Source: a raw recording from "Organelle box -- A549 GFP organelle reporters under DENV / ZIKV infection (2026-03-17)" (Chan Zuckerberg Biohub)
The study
Live A549 human lung adenocarcinoma cells, each well carrying one GFP-tagged organelle marker (NPM1, H2BC21, ACTB, SLC3A2 or G3BP1), are imaged in 3D every 6 h on a spinning-disk confocal: two uninfected wells, one Dengue-infected and one Zika-infected.

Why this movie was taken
It is one field of uninfected control well B1, one of 18 uninfected fields with this marker (wells A1, B1), for comparison with 9 Dengue and 8 Zika fields. It was not chosen for any event. Left: GFP-tagged NPM1, a nucleolus marker, as a maximum projection that may not span the cells' whole depth; gamma 0.7, fixed contrast, brightest parts can saturate. Right: label-free phase, one plane, reconstructed from brightfield. Five frames at 0, 6, 12, 18 and 24 h after the first frame; 0.353 µm per pixel. Filming began a few hours after virus was added to the infected wells; no virus was added here. Cells can move, divide or detach unseen between frames. No correction for bleaching, drift or focus; fields of one well may overlap.

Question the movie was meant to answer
Without virus, how do the NPM1-GFP signal and the cells' number, shape and position compare from frame to frame over 24 h?

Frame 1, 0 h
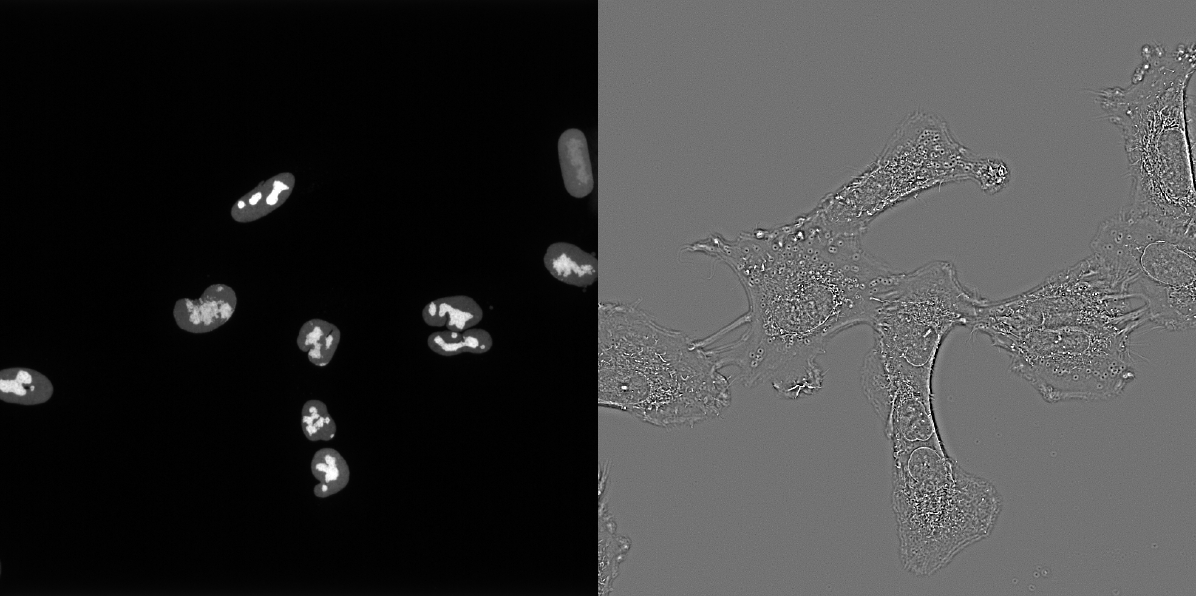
These are A549 lung adenocarcinoma cells, adherent epithelial-type cells that crawl and divide on the dish, each carrying GFP-tagged NPM1. NPM1 is an abundant RNA-binding protein that helps form the outer, granular layer of the nucleolus, where ribosomal subunits are assembled. It is known from other work to exchange constantly with the nucleoplasm, to redistribute when rRNA synthesis is disturbed, and to disperse as nucleoli disassemble in mitosis. With no virus added, this field shows how much nucleoli and cells vary on their own, the baseline for judging Dengue or Zika effects.

The cells now look attached and in interphase: ten nuclei are clearly visible, at least partly, none with condensed mitotic chromosomes or a rounded cell body. Sparse cells spread out and touch through thin extensions, leaving open substrate for migration. Most nuclei concentrate NPM1 in large, irregular, lobed nucleoli above a dimmer nucleoplasmic pool, as expected of cells busy making ribosomes. The cells already differ: one nucleus near the edge has only weak nucleolar enrichment, through a different nucleolar state or because its nucleolus lies partly outside the projected depth. Two nuclei lie pressed together in what seems a single spread cell body, possibly a binucleate cell or recent daughters.

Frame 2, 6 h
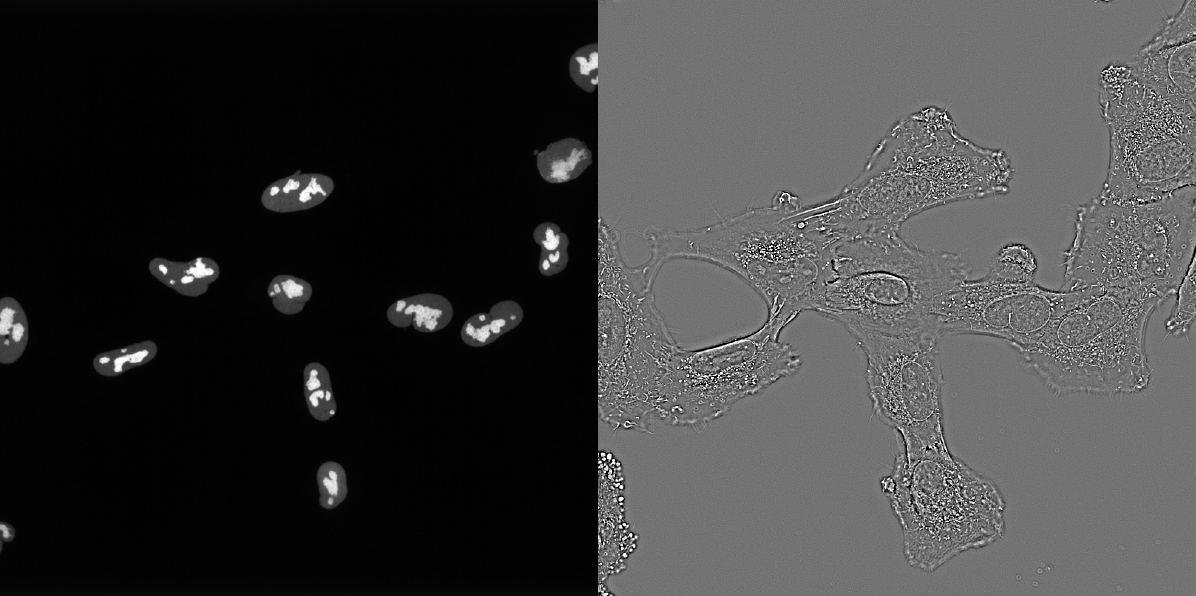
The cells have kept migrating and reshaping, and at least one has probably divided. Where one broad nucleus held dim, fragmented-looking NPM1, two smaller nuclei now lie about 37 µm apart, each with compact, bright nucleoli. Their nucleoli match piece for piece, one large body, one small sphere and a tiny dot, as could be expected if sisters rebuilt them from the same set of rDNA-bearing chromosomes. The earlier look would fit a cell nearing mitosis. No mitotic figure was caught, so an incoming cell remains possible. Thirteen nuclei are now at least partly visible, but those new at the edges may have crawled in.

Nucleoli are remodelled yet can keep their layout: the uppermost central nucleus still carries small, middle and large nucleoli in the same order after moving roughly 10 µm, and the left-edge nucleus has turned with its lobed nucleolus recognisable. The paired nuclei have moved from about 11 to 25 µm apart, favouring two cells, perhaps recent daughters, though no border between them is clear yet. NPM1 is clearly nucleolar in every nucleus visible, with no sign of stress-like dispersal. The weakly enriched nucleus has probably recovered: a nucleus within about 5 µm of its place, broader now, holds a distinct though frayed nucleolus.

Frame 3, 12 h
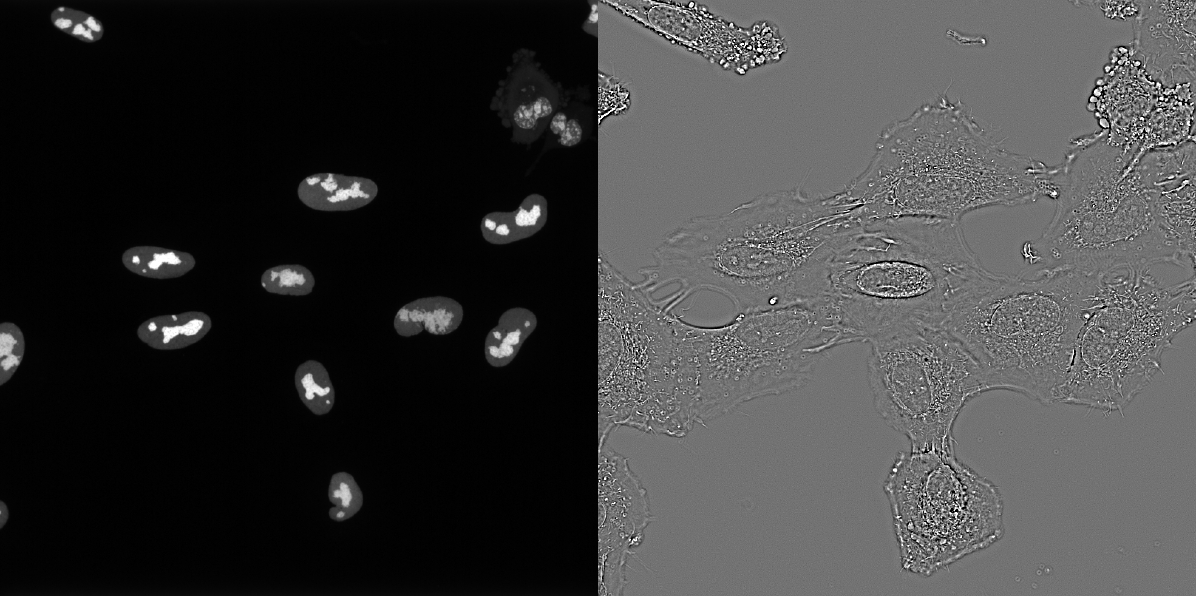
A cell in the upper right has probably divided, and its daughters are rebuilding their nucleoli. At 6 h a broad nucleus there held a dim, frayed nucleolus; two small, lobed nuclei now lie about 13 µm apart, with NPM1 scattered in many small foci and a faint pool in the cell bodies. In other cells, NPM1 released at mitosis re-enters the forming nuclei and gathers in prenucleolar bodies before compact nucleoli return. One daughter still blebs, as re-spreading cells often do. Apoptosis can also cause blebbing, but the matched pair favours recent mitosis.

This strengthens the earlier reading of dim, frayed nucleoli as a possible premitotic state. The broad nucleus right of centre has now taken on that look, so it may be nearing division. A border now runs between it and its former close partner, so those two are separate cells.

Elsewhere nucleoli stay bright, and the lower-central nucleus has fewer, more joined pieces, probably through coalescence. The two left-hand nuclei thought to be sisters have grown and still carry the same nucleolar pattern, which supports their common origin. Their cells spread and shrink the gap between them, while a blebbing, elongated cell has entered at the upper left. About fifteen nuclei are now at least partly visible.

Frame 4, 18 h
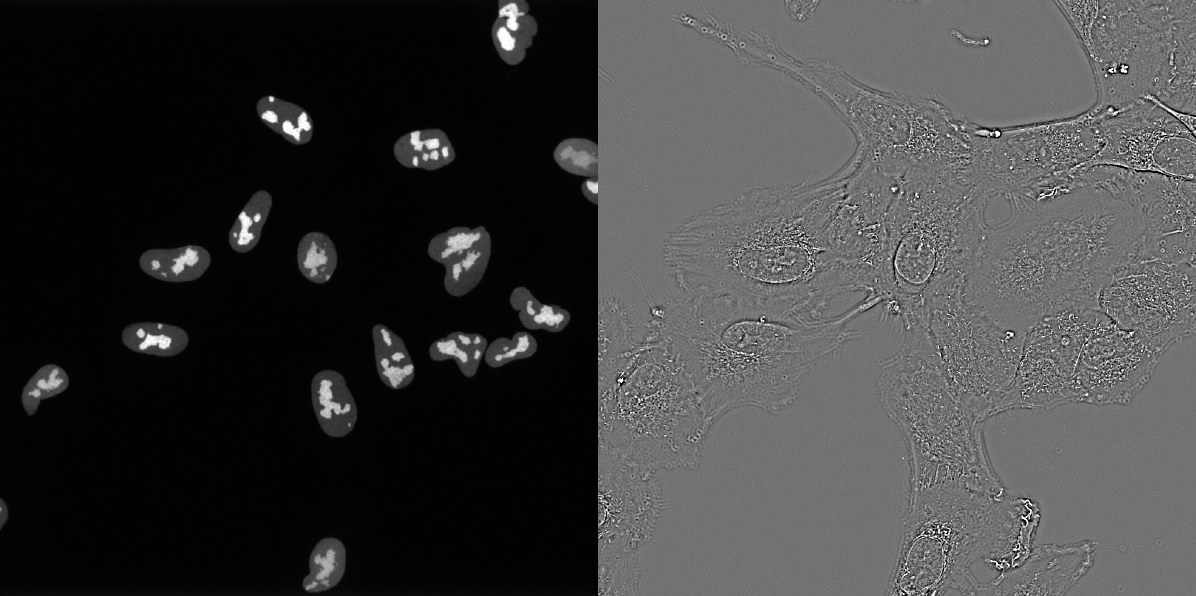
The cells have drawn into a denser group, and at least one crawled in. The blebbing cell at the upper left has migrated about 80 µm toward the others, at least 13 µm per hour, trailing a long tail it has yet to retract; its nucleus keeps the same nucleolar arrangement, and its blebs are gone.

No nucleus still scatters NPM1 through many small foci, so the recent daughters have either rebuilt compact nucleoli or left; crowding at the right prevents tracing them. Where the broad nucleus predicted to divide lay beside one neighbour, four smaller nuclei now sit, two of them side by side in small cells with a border between. It may have divided, but it could also be the tapered nucleus nearest its old place, with others pushed in.

The large, notched nucleus higher up is more likely its former upper neighbour, since it has the same one large and two smaller nucleoli and the same concave flank. Its nucleoli have become dimmer and frayed while the nucleus spread. Several other interphase nuclei also look frayed, so my premitotic reading is weaker: this texture may reflect nuclear spreading or nucleolar activity. The lower-central nucleus has enlarged by nearly half in projected area, keeping its branched nucleolus, now dimmer, perhaps because it flattened or grew. About eighteen nuclei are at least partly visible, and NPM1 remains nucleolar throughout.

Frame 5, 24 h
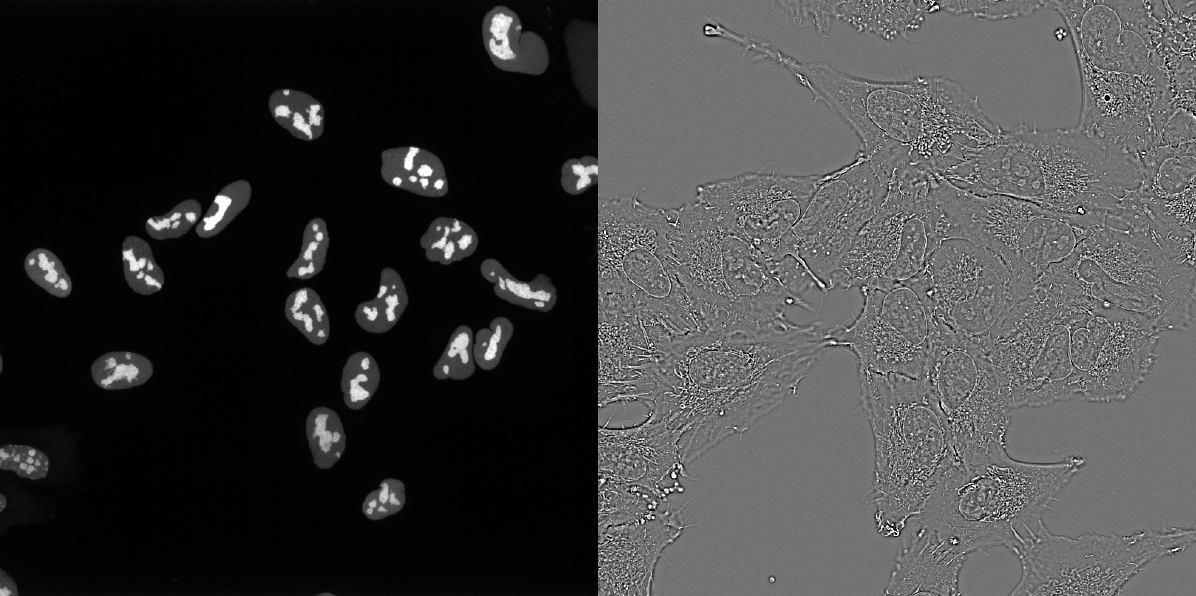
Division is probably adding cells while migration packs them together, taking the field to more than twenty nuclei at least partly visible. At the lower-left edge, one nucleus holds NPM1 in many small foci with a faint pool in its cell body, and a partial neighbour with its own faint pool lies about 16 µm away. This matches the recent daughters at 12 h, so it probably shows another return from mitosis; beaded blebs between the two cells fit re-spreading.

At the upper-right edge, a cell has probably been caught in mitosis. NPM1 fills a body about 32 µm long, longer than the nuclei here, evenly and at roughly the level of the cell bodies of the 12 h daughters, with no nucleolus, and faint NPM1-bearing strands lie around it like retraction fibres. A rounded cell in another uninfected field of this well looks the same. Because the frame edge cuts the cell and no chromosome marker is present, the stage is unknown.

In the centre, four compact nuclei occupy the area where the round, frayed nucleus and the large notched one lay. Both may have divided, partly restoring the premitotic reading, but crowding and unseen migration prevent tracing them. The lower-central nucleus remains undivided, and its projected area has partly shrunk back, so nucleolar texture is not a reliable predictor.

The elongated left-of-centre nucleus now probably carries one bright, continuous nucleolus where it had satellites, suggesting coalescence. Elsewhere NPM1 stays nucleolar, so uninfected baseline variation includes transient dispersal around division.

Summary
NPM1 helps build the nucleolus's outer layer, where ribosomal subunits are assembled, while exchanging with a nucleoplasmic pool. Other work shows that mitosis releases NPM1 and that it gathers again as daughters resume rRNA synthesis. Here, uninfected A549 cells kept mostly nucleolar NPM1 while they migrated, joined into a denser group and probably divided.

At 0 h, sparse interphase cells mostly held lobed nucleoli. By 6 h, an early nuclear pair had moved apart, and two smaller nuclei with matching nucleoli lay where one broad nucleus had been; they still matched at 12 h. At 12 h, paired nuclei at the upper right held scattered NPM1 foci with a faint pool in the cell bodies, as expected after mitosis. By 18 h, no visible nucleus had that pattern, and a tailed cell had crawled in about 80 µm from the upper left. At 24 h, a likely recent daughter at the lower left showed scattered foci again, and a cell at the upper-right edge with NPM1 spread evenly through it was probably in mitosis. Frayed nucleoli preceded two probable divisions but did not reliably predict division: the lower-central nucleus had one at 18 h and remained undivided.

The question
The movie answers partly. All five frames show that NPM1-GFP stays mainly nucleolar, with varied shape, number and brightness. The exceptions are one weakly enriched nucleus at 0 h, the scattered foci at 12 and 24 h, and the probable mitotic cell at 24 h. Visible nuclei, including partial ones, rise from about 10 to 13, 15, 18 and more than 20. Cells change from sparse and extended to a more connected group, with nuclei commonly moving 10 µm or more between frames. Division and entry cannot be separated fully at 6 h spacing. Saturation, projection and uncorrected bleaching limit intensity comparisons. One control field cannot itself establish a viral effect.

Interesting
The rod-shaped nucleus at 0 h has nearly even NPM1 and a relatively bright nucleoplasm. At 6 h a nucleus in almost the same place holds a distinct nucleolus, so if it is the same one, the state was reversible; that argues against a nucleus already entering mitosis. Passing nucleolar stress, or a nucleolus outside the projection, could explain it. I have low confidence in any one cause. Full stacks, a chromatin marker and imaging every few minutes would separate them.

The lower-central nucleus enlarged from about 170 to 250 µm² in projection between 12 and 18 h as its nucleolus dimmed and spread, then returned to about 200 µm² by 24 h without visible division. The partial reversal favours flattening of the nucleus over steady cell-cycle growth, but altered nucleolar activity remains possible. The change is fairly certain but its cause is not. Measuring 3D volume and total NPM1, with PCNA imaging and EU labelling of new RNA, would test this.

At 24 h, the deeply notched top-right nucleus carries its large nucleolus in one lobe, with none evident in the other. Unequal distribution of rDNA-bearing chromosomes or mechanical deformation might explain it; confidence is moderate for the asymmetry and low for the cause. rDNA FISH with lamin staining would help.

